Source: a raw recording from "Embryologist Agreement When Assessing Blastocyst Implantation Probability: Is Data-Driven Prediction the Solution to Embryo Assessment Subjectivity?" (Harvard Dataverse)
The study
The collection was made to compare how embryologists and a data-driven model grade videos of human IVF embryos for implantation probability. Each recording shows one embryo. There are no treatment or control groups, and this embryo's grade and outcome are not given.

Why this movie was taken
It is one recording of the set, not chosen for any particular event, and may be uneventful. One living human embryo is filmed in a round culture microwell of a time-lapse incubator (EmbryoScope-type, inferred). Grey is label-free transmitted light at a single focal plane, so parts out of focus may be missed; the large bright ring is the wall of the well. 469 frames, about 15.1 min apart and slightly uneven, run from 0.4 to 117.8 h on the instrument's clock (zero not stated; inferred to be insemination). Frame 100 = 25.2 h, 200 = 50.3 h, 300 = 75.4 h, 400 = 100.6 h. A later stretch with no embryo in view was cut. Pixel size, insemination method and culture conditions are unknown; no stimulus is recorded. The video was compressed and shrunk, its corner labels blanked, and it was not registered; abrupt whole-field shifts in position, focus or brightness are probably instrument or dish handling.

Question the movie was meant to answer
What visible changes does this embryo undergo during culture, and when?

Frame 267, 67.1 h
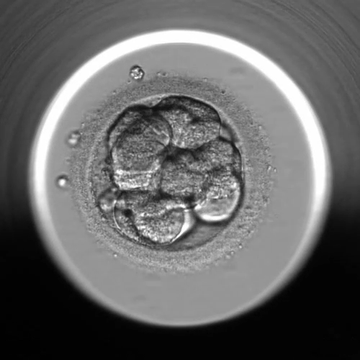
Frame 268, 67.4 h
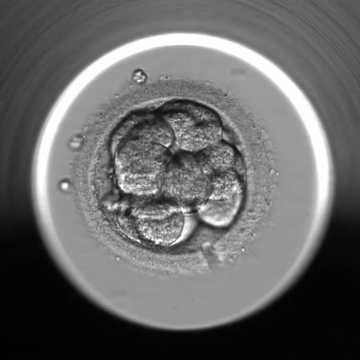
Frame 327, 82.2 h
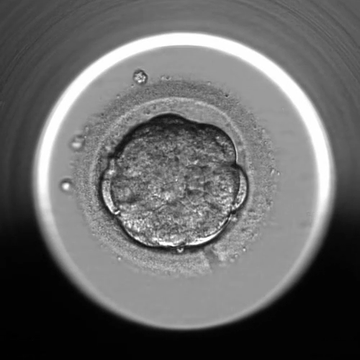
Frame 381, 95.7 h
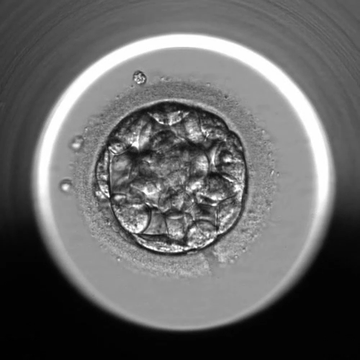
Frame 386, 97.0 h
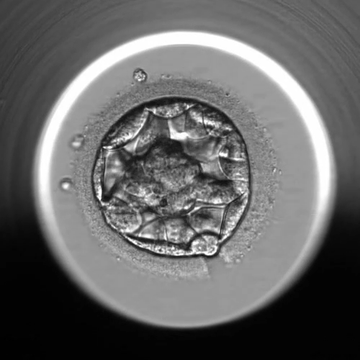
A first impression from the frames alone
Loosening episodes recur about every 14 h, as if a still-synchronous division clock keeps opening the compacted embryo. Seen: several blastomeres divide at about 62-63.4 h; borders return and a large marginal cell is replaced by smaller ones at about 76-77.4 h; outer cells bulge again at about 91 h after a smooth, sealed interval. Spacing is about 14 h each time. The next interval would fall near 105 h, when the rim shows many small bulging cells and the hernia has collapsed. Inference: the 91 h bulging just before cavitation may be another mitotic wave, and division-related loosening could help open the first spaces or promote leaks. This is a pattern from very few events, and part of the 105 h rounding later flattened, so the last point is weak.

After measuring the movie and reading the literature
Dividing cells briefly loosen the compacted human embryo
In this human embryo a largely sealed ball of cells opened as cells divided at about 77 hours and resealed within about three hours; the looser look near 91 hours may be another division round but no split was seen there, and neither a 14-hour clock nor a further round at 105 hours is supported.

After compaction a human embryo looks like one smooth mass, yet its cells still divide. The reader saw it open about every 14 h and proposed a still-synchronous division clock.

What speaks against that comes first. Of three claimed loosenings only one, at 77 h, opens and reseals. At 63 h the embryo was not yet compacted and borders simply stay visible; at 91 h border contrast keeps rising into cavitation (5.23, 6.03, 8.17). Border contrast and motion do not track each other better than circular shifts in this movie (24%) or in PQSD_1461 (48%). Chromosomes cannot be seen, full cell counts are impossible in one plane, and two late intervals cannot test a period.

What holds is narrower. Change inside the embryo comes in bursts at 24.5, 34.8, 47.3, 63.4, 77.8 and 91.3 h, the first three being obvious cleavages. Change outside the embryo is nearly flat at the late bursts, so drift or handling did not produce them, though a single focal plane can exaggerate borders. At 77 h two marginal cells can be followed from one to two while the mass opens, and it is resealed by frames 317-320. At 91 h lobes bulge and small cells appear, but no split could be followed. I put another division round there at about 60%; early cavitation without division is the main rival. At 105 h, change is irregular from 99 h while the hernia fills and empties, so rounding is more likely due to pressure.

The late intervals are 16.1, 14.4 and 13.5 h, not a fixed 14 h. PQSD_1461 repeats one opening and resealing at 83 h, with one cell followed through its split, and has intervals of 17.1 and 13.4 h. VXVR_835 and NUTV_830 show dispersed activity; in NUTV_830 borders do follow motion, but with maxima about 5 h apart. So 2 of 6 late bursts, in 2 of 4 embryos, show the full cycle. That division causes the loosening is inferred from timing.

The dataset record does not mention it; the source paper was not found in open text. The behaviour is known. Hur and colleagues reported decompaction and recompaction in 59.8% of 281 human morulae, division-linked in 28.5% of those (PMC9883889). Watanabe and colleagues showed dividing mouse morula cells rounding up and partly decompacting (PMC4034423). What is left is timing in one or two embryos. This is a clear example of a known behaviour, with an overstated period and an unsupported last point.

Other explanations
1. The 91 h change is early cavitation or cell contraction without mitosis, about 40%. For: broad burst (89.0-94.5 h), border contrast rises into cavity formation and never falls, no split followed. Against: lobes bulge from frames 355-359, about 3-4 h before clear spaces, at roughly the expected interval.
2. Division-independent decompaction (28.5% of decompacting human embryos were division-linked in PMC9883889). Against at 77 h: two splits seen during it, about 8%. Open at 91 h.
3. Focus, drift or handling, under 3%: outside-embryo change is near flat at the bursts. Focus change inside the embryo alone cannot be fully excluded.
4. The 105 h rounding is pressure loss or squeezing through the zona gap, about 75%. For: hernia emptying and refilling, flattening by about 107 h. Against: some rim cells are small and round as dividing cells would be.
5. The spacing is coincidence: two late intervals per embryo cannot test periodicity.

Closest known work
Nearest: PMC9883889 (Hur 2023; opened, selected passages and discussion). Same: human embryos, EmbryoScope, decompaction and recompaction in 59.8% of 281 morulae, repeated in 17.8% of those, division-linked in 28.5%. Differs: yes/no annotation, no interval analysis in the parts read; authors say it did not appear predominantly division-linked.
PMC4034423 (Watanabe 2014; opened). Same: dividing morula cells round up, become superficial, embryo partly decompacts, with H2B-GFP and also in freshly isolated morulae. Differs: mouse; no recurrence interval in the parts read.
PMC7571684 (opened by keyword): human fourth-division order and inner cell mass allocation; no decompaction in passages read.
PMC5081708 (not opened, abstract): cycle lengths in 2- to 8-cell human embryos. PMC10772106 (not opened, abstract): compaction and ploidy.
Left as new: only timings in one or two embryos.

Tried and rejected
First motion measure used a misplaced well centre, redone. Automated outline roughness failed on loose stages (overlay cuts through cells), so it is unused. Border-motion cross-correlation did not beat circular shifts in main (0.24), PQSD_1461 (0.48) or VXVR_835 (0.095), and did only in NUTV_830. Tests needed but impossible here: chromosome condensation, full cell counts (one plane, no stain), formal periodicity (two late intervals per embryo), causation (no intervention), the other 139 recordings (not available). All ten searches were used.

